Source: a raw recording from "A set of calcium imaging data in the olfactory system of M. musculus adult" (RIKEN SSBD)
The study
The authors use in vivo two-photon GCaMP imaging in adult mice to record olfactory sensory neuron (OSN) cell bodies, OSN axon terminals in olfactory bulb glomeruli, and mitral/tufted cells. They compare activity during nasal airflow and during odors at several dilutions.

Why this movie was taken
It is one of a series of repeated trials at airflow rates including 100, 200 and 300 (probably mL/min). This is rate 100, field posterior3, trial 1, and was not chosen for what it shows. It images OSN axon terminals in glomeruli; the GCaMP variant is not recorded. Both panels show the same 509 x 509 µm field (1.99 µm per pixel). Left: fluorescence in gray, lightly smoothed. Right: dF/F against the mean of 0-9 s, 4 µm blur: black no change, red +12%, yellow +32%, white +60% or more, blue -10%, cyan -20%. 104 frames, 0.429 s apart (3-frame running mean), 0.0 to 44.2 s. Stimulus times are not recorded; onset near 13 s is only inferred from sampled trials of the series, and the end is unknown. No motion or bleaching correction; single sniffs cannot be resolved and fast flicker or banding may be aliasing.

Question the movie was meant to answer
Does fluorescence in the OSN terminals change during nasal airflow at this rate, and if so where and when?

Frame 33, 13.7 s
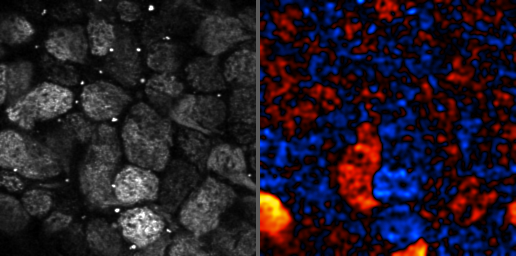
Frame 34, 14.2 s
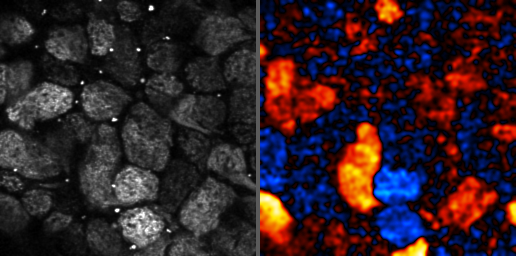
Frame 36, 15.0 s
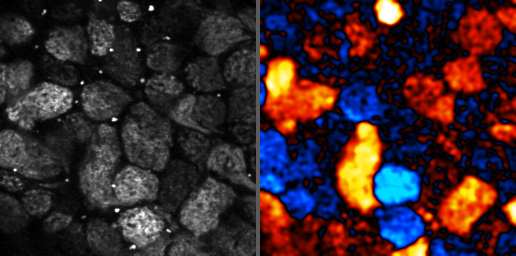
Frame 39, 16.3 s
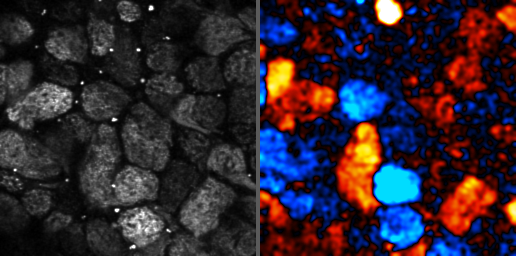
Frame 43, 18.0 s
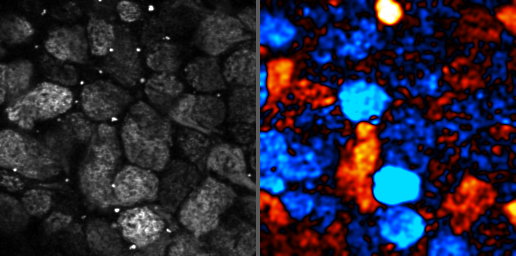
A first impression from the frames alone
The first responder fires, fades during airflow, and regains calcium after the stimulus apparently ends. Seen: this glomerulus leads at 13.3 s, peaks near 30% at 14.2 s, sinks to 6-8% and nearly to baseline at 24.9 s. It then climbs to about 12% by 32 s and still holds 6-7% at 44.2 s. The quiet surroundings do not follow. Inference: one process excites these terminals, and a second one (adaptation, presynaptic inhibition or reduced tonic drive) opposes it; the late gain could be release from the second. From the earlier summary, dip and regain recur in both repeats, and at higher rates the response turns to about -20%, which fits a competition that tips with flow.

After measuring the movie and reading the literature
Airflow burst, fade, then a post-flow calcium regain
In one cluster of smell-nerve endings in a mouse's brain, calcium jumps when air apparently starts flowing through the nose, fades, and then, about when the flow seems to stop, rises again and stays above its starting level until the recording ends, in four of four trials at the gentlest flow.

The stimulus end, the breathing and the matching nose cells were not recorded, so cause and site stay untested. What is seen is a three-phase response in one dim glomerulus cut by the lower left edge. Its sensory nerve terminals respond at 13.3 s, ahead of five other ROIs by one to three frames in all six movies; a dim strip just below shares that onset in four. In the main trial dF/F is 31% at 14.2 s, 8% during the plateau, 2% near 24.5 s, 12% at 30-36 s and about 9% at 44 s. Four of four rate-100 trials show this order, the late gain being 9-15% dF/F.

Ordinary explanations do not produce the gain. Motion is at most a quarter pixel. Dim quiet tissue averages near zero, though a single block reached 21%. Every third frame alone shows the same course, so the running mean is not the cause. The glow of an excited structure below adds to the plateau and notch but is gone at 30-36 s in three of four trials, and subtracting it in the fourth removes little. Focus shift is unlikely, not excluded. The late and burst maps match at 100, but two overlapping glomeruli remain possible.

Timing links the notch to a presumed offset: other excited glomeruli mostly leave their plateau at 24.0-25.3 s at 100 and 22.7-24.5 s at higher rates. A fixed clock time cannot be separated from an offset.

Two of two higher-rate trials support an opposing process: the burst gives way to -17% (200) and -10% (300) dF/F, with slow return. They do not show the notch and regain above baseline, although the 200 trial ends slightly above it. Depth is not ordered by rate. At 100, release alone cannot explain the overshoot, sums of neighbouring waveforms fail, and strongly suppressed neighbours do not overshoot. I therefore add a slow positive after-effect, which two excited neighbours also show at 200 and 300, one with a mild notch. Adaptation, reduced receptor drive, presynaptic inhibition, trace odor and altered breathing all remain.

The nearest paper opened, PMC13116878, reports that airflow shapes glomerular basal activity and cites airflow responses in about half of glomeruli. Left as possibly new is the post-flow gain and its change with rate. The likely source, Iwata and colleagues 2017, could not be read and may plot it. The claim covers one glomerulus in one field.

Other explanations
These can combine, so they need not sum to 100%.
1. Slow positive after-effect masked during flow (prolonged firing or slow calcium clearance), with no rebound: about 40% as main source of the late gain. For: tails in two excited neighbours at 200/300. Against: their tails at 100 are small where this one is strongest.
2. Rebound, or release onto raised tonic drive: about 30%. For: rise starts near the shared presumed offset, 4 of 4. Against: strongly suppressed neighbours do not overshoot (blue glomerulus end 0 to -10%); overshoot is small at 200 and absent at 300 by 44 s.
3. Trace odor in the air line or lingering in the nose instead of mechanical drive: about 20%. Air purity undocumented; untestable here.
4. Changed breathing after flow: about 20%. No respiration trace.
5. Out-of-focus glow from an excited structure below: supplies part of the plateau and notch. Below 5% for the regain, because the glow is -1 to +3% at 30-36 s in three 100 trials; in 100_2 it stays +17%, against which the ROI keeps +5.0 of +5.3 units after subtraction.
6. Axial movement or focus: about 10%. For: sharpness proxy changes by -8.5 to +7.9% late, bright neighbours become mottled. Against: its sign varies while the regain is always positive at 100. No static label, so not excluded.
7. Two glomeruli overlapping in depth, one phasic and one late: about 15%. For: peak-late correlation is absent at 200/300 (-0.53, 0.23), though there the late signal is negative. Against: r 0.76-0.91 at 100, and every sub-region shows burst and regain.
8. Blood flow or pH: low; not tested.
9. Raw-data processing: the running mean spreads events by about one frame and cannot make a 20 s gain. Fixed-window baseline normalisation would show drift as gain, but quiet blocks do not gain. Projection does not apply to a single plane; the glomerulus is cut by the image edge, so only part of it is sampled.

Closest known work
Nearest opened: PMC13116878 (passages). Same: nasal airflow contributes to glomerulus-specific basal activity, and it cites earlier work that about 50% of glomeruli have airflow responses in OSN axons. Left as new: the time course at one glomerulus, a burst, a fade and a gain after presumed flow end, and net suppression at higher rates. The passages read give no such time course.
PMC7378796 (opened): OSN terminals lock to sniffing; no continuous-flow offset in the passages.
PMC7335155 (opened): odor antagonism in OSN terminals; names GABA-B and D2 presynaptic suppression as an alternative and images cell bodies. Same candidate mechanism, different stimulus, no post-stimulus gain in passages.
PMC4994068 (opened): fly OSN terminals return quickly to baseline while peripheral firing outlasts strong odor. Same idea of a long after-effect opposed by presynaptic inhibition; opposite result at the terminal.
PMC6597857 (opened): clean-air inhalation can suppress mitral/tufted cells; transients after odor attributed to incomplete clearance. Different cells.
PMC9352350, PMC11021479, PMC5615249 (opened): nothing matching in passages. PMC12248032 (opened): search words not found. PMC5676773 (abstract only): odor inhibits basal OSN activity in flies.

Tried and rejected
Glow as source of the regain. Global drift or bleaching: whole-field change at 30-36 s is -2.2 to +2.7% at 100, -0.5% at 200, but -6.6% at 300, so the 300 depth may be slightly exaggerated. In-plane motion. Focus proxy (inconsistent sign, not a full test). Linear mixture of field waveforms (fails at 100). Frame shift of the 200 field as cause of the dip: moving the ROI 3-4 px gives the same trace, with end level +15 to +17%. Running-mean overlap.
Corrections to my first draft: the reader's dF/F amplitudes are right (31, 8, 2, 12, about 9%), and I withdraw my remark that 30% is low. I also withdraw the remark that -20% is only the colour limit: the 200 trial averages -17 to -19% on that clipped scale, the 300 trial -10 to -14%. Saying nothing overshoots at 200 was wrong: it ends at +11% (left panel), similar to 100_3's end level (+15%). 'Other glomeruli fall from 23.2-24.5 s in all movies' is narrowed, since at 300 some leave the plateau from 22.7 s and a few detections are late.

